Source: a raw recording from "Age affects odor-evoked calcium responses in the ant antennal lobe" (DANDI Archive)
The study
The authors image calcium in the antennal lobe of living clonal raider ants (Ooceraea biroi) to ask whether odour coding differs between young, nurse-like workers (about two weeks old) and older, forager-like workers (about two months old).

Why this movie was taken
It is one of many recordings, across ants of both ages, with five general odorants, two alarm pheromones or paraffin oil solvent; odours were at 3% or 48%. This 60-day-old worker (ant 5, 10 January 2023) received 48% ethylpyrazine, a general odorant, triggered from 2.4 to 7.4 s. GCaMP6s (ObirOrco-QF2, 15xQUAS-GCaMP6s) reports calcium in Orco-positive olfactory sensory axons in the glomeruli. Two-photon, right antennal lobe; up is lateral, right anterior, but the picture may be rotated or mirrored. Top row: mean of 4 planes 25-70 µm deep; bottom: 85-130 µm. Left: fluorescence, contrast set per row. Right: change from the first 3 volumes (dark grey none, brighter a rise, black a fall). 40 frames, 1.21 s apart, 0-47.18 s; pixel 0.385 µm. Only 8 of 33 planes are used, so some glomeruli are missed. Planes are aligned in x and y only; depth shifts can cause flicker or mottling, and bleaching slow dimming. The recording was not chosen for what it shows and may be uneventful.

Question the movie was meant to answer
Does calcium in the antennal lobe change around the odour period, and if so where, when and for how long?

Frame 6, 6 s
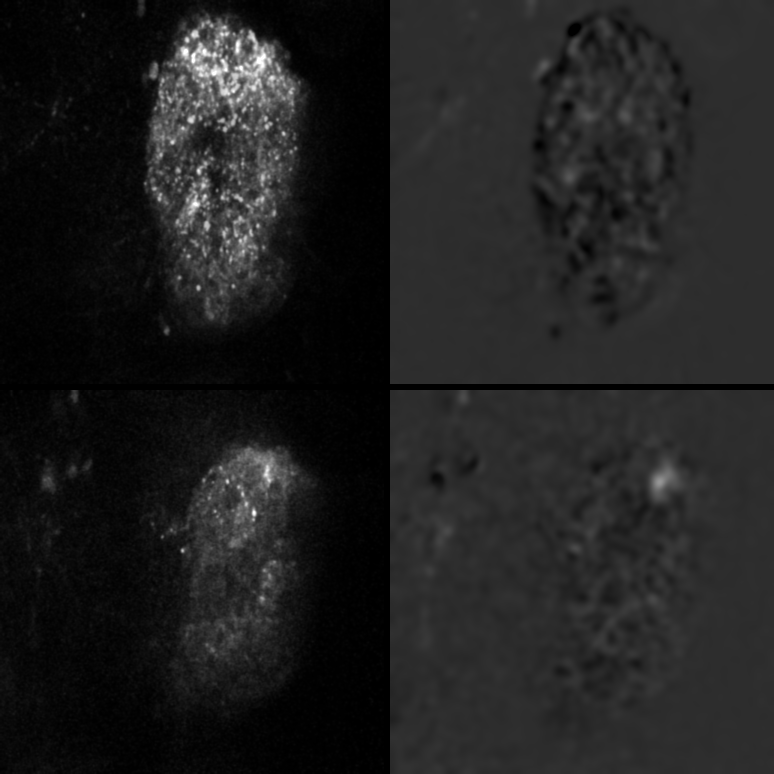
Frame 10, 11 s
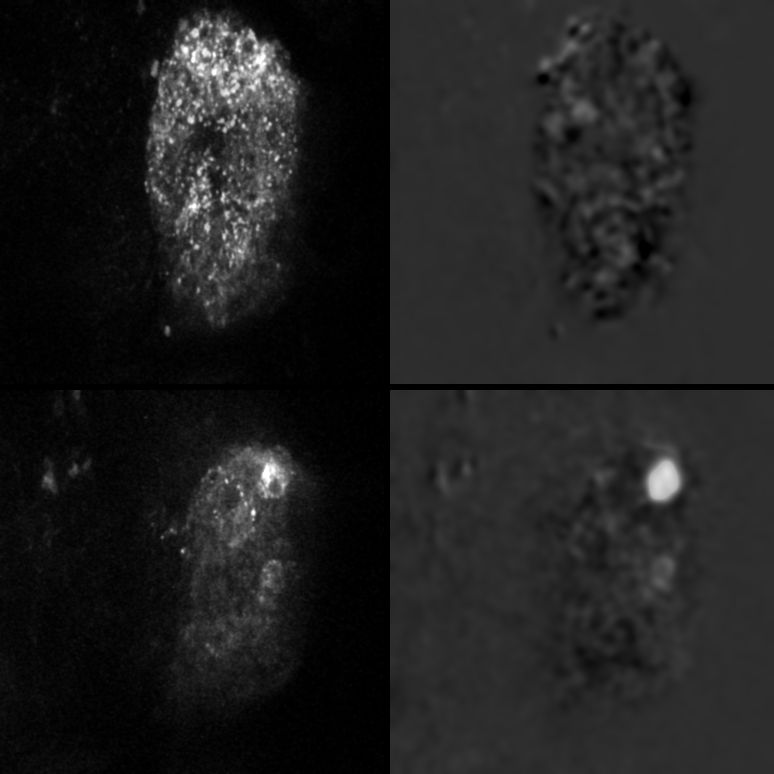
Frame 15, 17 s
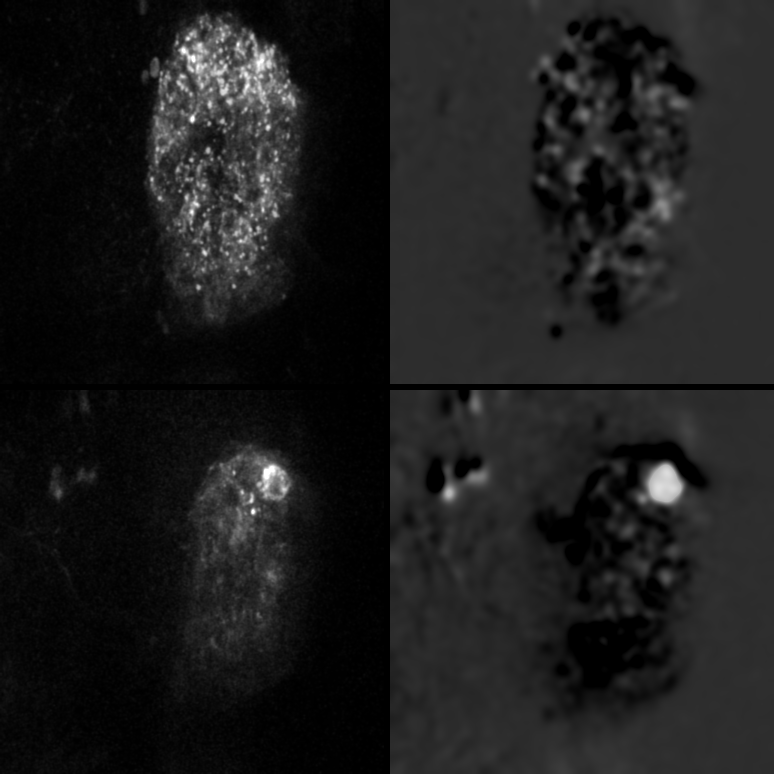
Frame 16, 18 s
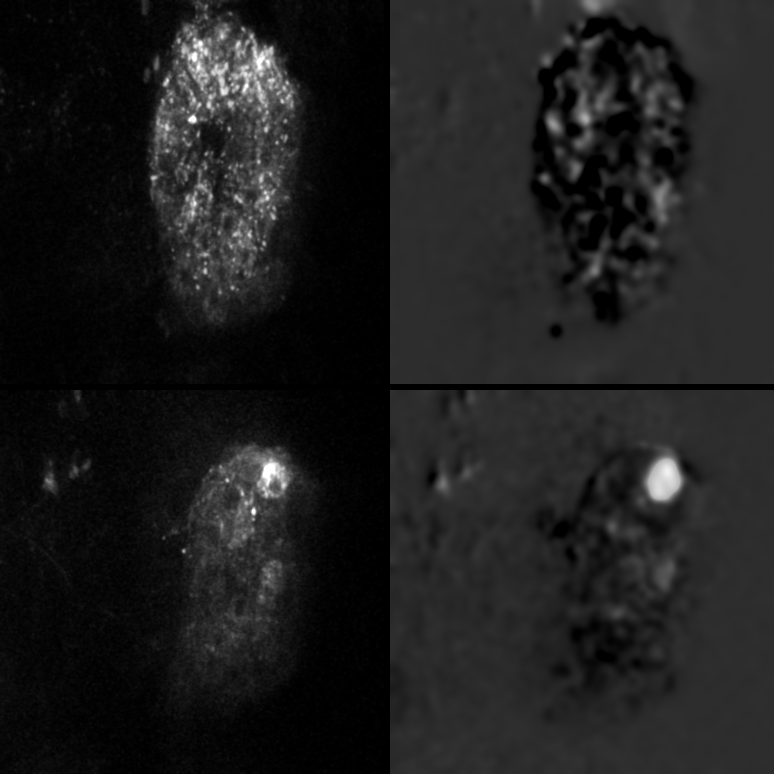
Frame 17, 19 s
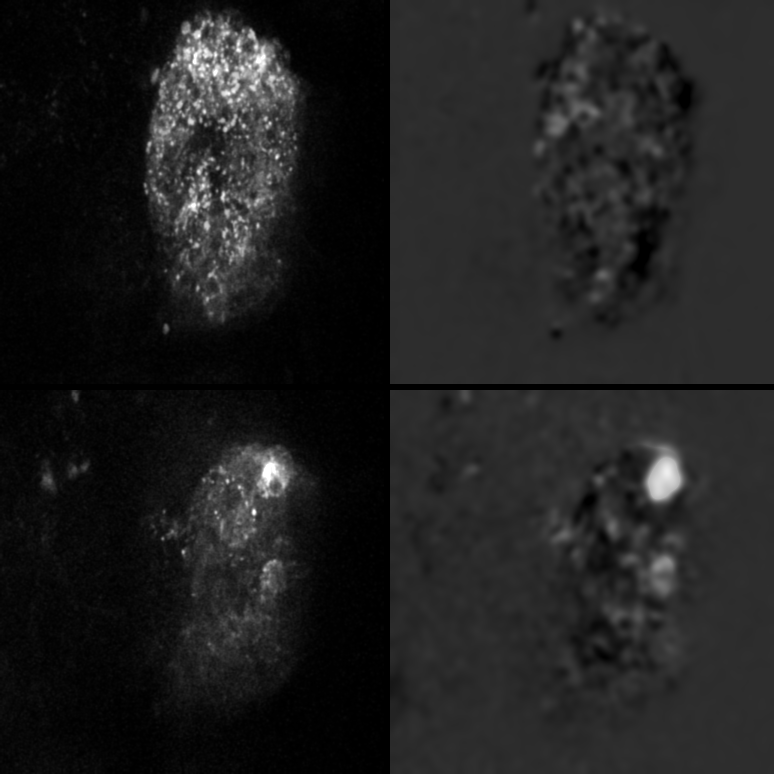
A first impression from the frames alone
Sensory axon calcium stays at a plateau almost 40 s after a 5 s odour trigger, with no sign of decay. GCaMP6s rises from 6 s, creeps on to about 140% above baseline by 16 s and holds near 130-150% in undisturbed volumes to the end. It survives every brain lurch. Known GCaMP6s decay is far shorter than this, so the axons probably keep firing or calcium clearance is blocked. Either ethylpyrazine lingers at the antenna or these receptor neurons shut off very slowly. If slow shut-off is a property of this receptor channel, time after odour would be poorly coded by it. Indicator saturation could also flatten the plateau and hide a slow decline.

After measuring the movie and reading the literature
Ant smell signal outlasts odour by 40 seconds
In one trial of one old ant, a cluster of smell-nerve endings lit up after a five-second puff of ethylpyrazine and stayed lit to the end of the recording, almost 40 seconds later, but the odour may simply have lingered at the antenna.

The cause cannot be tested here: no movie measures odour at the antenna or firing, and none uses paraffin oil alone. What follows is the seen part, then inference.

Seen. A 60-day-old clonal raider ant smelled ethylpyrazine, from a 48% vial, for a nominal five seconds. One deep glomerulus, a cluster of sensory axon endings, brightened from about 5.5 s, reached 90% of its level at 13.6 s, and stayed there: 143% above baseline at 18-25 s, 142% at 40-47 s. Never-clipped pixels agree, lurches only dent it, and no other window of the lobe away from it behaves this way. A test letting the mask move hints at a slight decline. The first reader's description holds for this movie.

Absence of decay is seen in 1 of 4 ethylpyrazine movies. A response lasting to the end appears in 3 of 4, from 2 of 3 ants, but the same ant's other trial declined to 87% and another ant's to about 80%. The third ant showed no deep response. Ethanol at 48% in the first ant did not evoke it. Starting levels were normal in both trials of that ant, so carry-over is unlikely, though trial order is unknown.

In 2 of 2 trials of that ant, a weaker glomerulus fell to 33% and 40% of its earlier level while the main one held 100% and 87%. Choosing its ROI at the early maximum and general dimming exaggerate that fall, but the two signals do differ in shape.

Inferred. Odour that lingers and fades would hold a sensitive channel near its ceiling while a less sensitive one drops (about 50%). Adsorbed odour is a documented source of sustained responses. Slow shut-off particular to one receptor would look the same (about 35%). Sensor ceiling or slow calcium clearance may flatten the top. Averaging four planes could hide a modest decline but does not readily explain the rise, and the recording stops at 47 s.

The paper counts activated glomeruli from a peak window and says ethylpyrazine activated none of its six focal glomeruli; the text and captions I read give no time course for this one. Figures and supplements were not viewable. The nearest paper opened reports fly receptor neurons firing for minutes after half-second pulses and likens this to certain pyrazines. What remains is one ant example of a known kind, cause open.

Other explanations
Receptor-neuron-intrinsic slow shut-off, about 35%. For: shut-off differs between two glomeruli in the same air; some single brief pulses drive fly receptor neurons for minutes, and a paper likens this to a class of pyrazine ligands for Or33a and Or59b (PMC4735300). Against: sensitivity differences explain the same split; nothing here measures firing; duration differs between two trials of the same ant.
Indicator ceiling or slow calcium clearance alone, about 10%; may add to flatness under either main reading. For: flat top. Against: ROI level reached about 160% and then fell in the same ant's other trial, so no hard ceiling there. That GCaMP6s decays much faster than this is established knowledge, not measured here.
Depth shift, bleaching or display scaling as the cause of the rise, about 2%. Against: fixed ring-shaped glomerulus, recovery after lurches, absent with ethanol. A slow depth drift hiding a modest decline is not excluded.
Air switching or solvent, about 3%. Against: with 48% ethanol the transferred mask stays mostly within -7 to +19% (one volume -21%) with motion; the paper says ants were checked with paraffin oil first.

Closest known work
Nearest opened: PMC4735300, Boyle 2016: 0.5 s pulses of some odorants give fly Or42b neurons tonic firing for minutes, likened to pyrazine ligands for Or33a and Or59b (citing Montague 2011). Same: receptor-neuron activity far outlasting a short odour. Differs: fly, antennal spikes; ethylpyrazine is not named in the passages read. Left as new: one ant example seen as axon calcium in one glomerulus, cause untested.
PMC3116233, Montague 2011: tried, not in the open collection; title and citation only.
PMC11449909 (passages opened): attributes earlier sustained moth receptor responses to odour adsorbed on tubing, yet some activity over 15 min remained with low-adsorption delivery. Differs: moth, pheromone.
PMC5960692 (opened): fly receptor-axon calcium, median 27% prolonged responses after 10 s odour. Differs: fly, other sensor.
PMC6581506 (opened): axon calcium sustained while odour is present. Differs: odour present throughout.
PMC4994068 (opened): intense odour gives sustained peripheral activity; lingering odour versus cell mechanism left open.
PMC3787389 (opened): no pyrazine passage found.
PMC3678969: tried, not open.
PMC2841603 (ant calcium imaging): not opened.
PMC11265976: source paper, opened.

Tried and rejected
Rejected as cause: display clipping (never-clipped pixels); motion (stable volumes, shifted masks, matched windows); bleaching (the rest of the lobe falls); fixed bright structure (absent under ethanol with registered mask).
Averaging: each panel is the mean of 4 planes 15 um apart, aligned in x and y only. Averaging dilutes dF/F and may mix neighbours, and slow depth drift could hide or add a modest decline; it does not readily make a glomerulus-shaped +140% rise that returns after each lurch. The excerpt ends at 47 s, so the true duration is unknown.
Against my reading or limiting it: rec_16049113 shows no deep response, and missed planes or weak deep signal are only possible excuses; the other two responding trials decline; the other ant's response peaks late, about 25-33 s, and its ROI is fragmentary; the shifted-mask test hints at slight decline; ROIs were chosen from the response itself; the rest of the main lobe dims about 10%, so the second glomerulus's fall is partly dimming. Trial order and gap are unknown (only the main session id, t178, was given); start levels were normal in both trials, which argues against a standing carry-over.

